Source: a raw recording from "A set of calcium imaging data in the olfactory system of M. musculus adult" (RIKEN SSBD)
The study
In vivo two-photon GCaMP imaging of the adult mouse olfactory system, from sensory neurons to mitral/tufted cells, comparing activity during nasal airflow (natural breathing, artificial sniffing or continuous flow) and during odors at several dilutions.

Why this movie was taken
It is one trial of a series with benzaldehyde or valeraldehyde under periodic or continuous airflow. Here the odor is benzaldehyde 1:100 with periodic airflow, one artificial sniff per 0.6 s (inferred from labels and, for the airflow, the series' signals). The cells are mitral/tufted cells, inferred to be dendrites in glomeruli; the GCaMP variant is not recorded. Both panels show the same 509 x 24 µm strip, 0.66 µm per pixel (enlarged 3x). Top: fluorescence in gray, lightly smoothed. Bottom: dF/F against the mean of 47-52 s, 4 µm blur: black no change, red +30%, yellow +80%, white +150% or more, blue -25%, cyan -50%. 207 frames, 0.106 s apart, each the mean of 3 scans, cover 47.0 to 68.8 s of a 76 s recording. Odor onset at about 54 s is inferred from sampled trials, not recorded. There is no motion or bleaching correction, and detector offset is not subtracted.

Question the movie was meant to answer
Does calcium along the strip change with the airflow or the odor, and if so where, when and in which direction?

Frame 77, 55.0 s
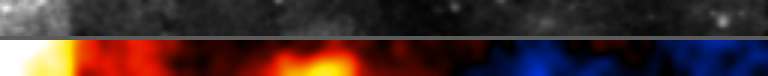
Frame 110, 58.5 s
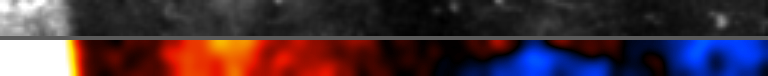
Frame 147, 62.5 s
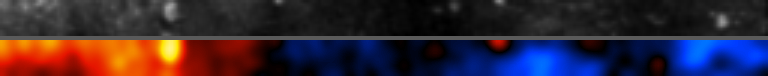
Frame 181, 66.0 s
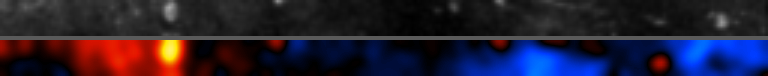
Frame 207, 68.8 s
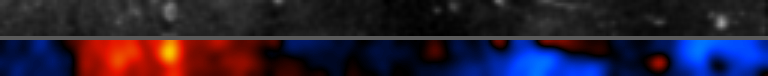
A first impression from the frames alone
A strongly airflow-driven glomerulus loses its rhythm at odor onset and does not regain it for at least 8 s after odor. Seen: the patch swings from about -22% to +30% every 0.60 s before odor, reaches only about 10% on the first odor sniff, then has no visible swing through 68.8 s. Its signal keeps sinking, from about -12% to -25% or lower, even as far-end excitation fades. Airflow pulses still drive other tufts after 61 s, so missing airflow does not explain the loss. The notes report that valeraldehyde trials spare and restore the swing. Inference: loss that outlasts neighboring excitation fits persistent receptor antagonism, reduced glutamate release or slow inhibition better than lateral inhibition tied to ongoing far-end activity. Part of the late sinking could be focal drift or bleaching.

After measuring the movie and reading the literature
Benzaldehyde silences a glomerulus's sniff rhythm for seconds
In one recording, brain regions that pulsed with every puff of clean air stopped pulsing when benzaldehyde arrived and stayed silent for at least eight seconds after the odor was switched off, although traces of odor probably still reaching the nose may explain why.

What could not be tested comes first: the effect rests on one benzaldehyde periodic-airflow trial (1 of 1), with no blank trial, stimulus trace, airflow trace or input imaging. Its cause is open.

What is seen: before odor, a bright patch (A) and a second patch (B) brighten with every artificial sniff. When benzaldehyde arrives this rhythm collapses within about two sniffs. The swing in A drops from 99 units to 1.3, at the noise; after odor at most 8 units remain, out of phase with the original. The loss lasts to the end of the movie and is not confined to one glomerulus: 28 of 28 rhythmic blocks in the right part of the strip have lost at least 80% of the old in-phase rhythm after odor, against 0 of 27 in each of two valeraldehyde trials. Drift of about 0.7 um occurs mostly after the collapse. The signal plateaus from about 61 s near the level A reaches whenever its drive is absent, which fits silence better than bleaching.

In the two valeraldehyde trials A keeps about three quarters of its swing, goes nearly flat for 1-1.5 s after odor, then rebounds above its starting amplitude. But valeraldehyde itself excites A strongly in continuous air, so "spared" rhythm there may be odor drive.

Two facts change the first reader's interpretation. First, under continuous air benzaldehyde excites A and B on the first pulse and then lets them fall, so antagonism alone is not enough; yet in the periodic trial A shows no net activation (131 against 138 units), which speaks against my own reading. Second, the rhythm left elsewhere after odor is not ordinary airflow drive. The left-middle region swings nine times more than before odor, decays over seconds, and 27 of 33 rhythmic left blocks have shifted phase. My inference is that residual benzaldehyde was still drawn in with each sniff. The silence may then outlast the odor valve but not the odor. Altered nasal airflow could also produce a strip-wide change and is not excluded, nor is slow bulbar inhibition.

The nearest opened paper, PMC11633753, reports that strong odor drives the most sensitive glomerulus into brief activity, a fall below baseline and a delayed rebound, attributed to depolarization block in the nose. Suppressed mitral/tufted calcium usually accompanies reduced glutamate input (PMC8059884). Left as new is only the seconds-long loss of the clean-air rhythm after odor, in one trial; the likely source paper could not be opened and may plot it. A repeat with odor and flow sensors and a fast clean-air flush would decide.

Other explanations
1. Receptor antagonism or inverse agonism alone, prolonged by lingering odor (about 20%). For: loss within 1-2 sniffs; no net activation of A in the periodic trial. Against: first-pulse excitation of A and B under continuous air.
2. Changed nasal airflow after benzaldehyde, for example partial blockage or irritation (about 16%). For: 28 of 28 right-hand blocks lose the old rhythm and most left blocks change phase. Against: sniff-rate drive persists on the left at the same 1.67 Hz; valeraldehyde trials 94-95 swing normally, if numbers follow recording order. No airflow trace, so not testable here.
3. Slow bulbar inhibition outlasting odor (about 13%). For: these are mitral/tufted signals and the left regions are strongly driven. Against: A swings under valeraldehyde despite strong left-middle activation, though different glomeruli are recruited; PMC8059884 found suppressive mitral/tufted calcium nearly always paired with lower glutamate. Not excluded.
4. True long-lasting silencing without odor present (about 7%). The left-region signal suggests odor was still there, but this was not measured.
5. Focus drift, bleaching, display (about 2% for the loss). Drift follows the collapse; valeraldehyde trials recover in full.

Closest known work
Nearest, opened: PMC11633753. In mitral/tufted dendrites and nerve terminals, strong odor gives a brief response, a fall below baseline and a rebound whose delay depends on strength; modelled as depolarization block. Same: transient then suppression (benzaldehyde in continuous air), short silence and rebound (valeraldehyde). Differs: other odors; the passages read do not describe loss of airflow rhythm. Left as new: loss of the clean-air sniff rhythm that continues at least 8 s after odor, in one trial.
PMC8059884 (opened in part): suppressed mitral/tufted calcium nearly always accompanied by suppressed glutamate input. Differs: no airflow-rhythm loss outlasting odor in the passages read.
PMC7335155 (opened in part): antagonism in sensory neurons, in odor mixtures rather than against airflow drive; cites Inagaki et al. 2020 on widespread inhibition (not opened).
PMC4585128 (opened): 30 s odor habituates glomerular odor responses for minutes, attributed to sensory-neuron adaptation. Differs: test is odor, no airflow rhythm.
PMC13116878 (opened in part): airflow contributes to basal glomerular activity; summarises Iwata 2017.
PMC7378796 (opened in part): sniff-locking of sensory and projection neurons, citing Iwata 2017.

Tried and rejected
Focus loss at onset: rejected, drift comes later. Repeated frames, and zero or saturated pixels in A: none in this trial. Bleaching as the cause of sinking: unlikely, the level plateaus and valeraldehyde trials return. Missed weak rhythm: an injected 5-10% rhythm is seen during odor; after odor the limit is about 20% because of the shifted residue. A change of sniff rate: rejected, other regions stay at 1.66-1.69 Hz. Averaging: about 5.7 samples per sniff cycle, and the same processing keeps the rhythm before odor and in both valeraldehyde trials; rhythms above about 4.7 Hz would be invisible. Excerpt: the movie stops at 68.8 of 76 s, so later recovery is unseen. Projection: single strip, not projected. The first reader's point that other tufts prove normal airflow: rejected as stated. My earlier idea that rising troughs in A show activation: not upheld, its mean does not rise. First registration script failed and was rerun.

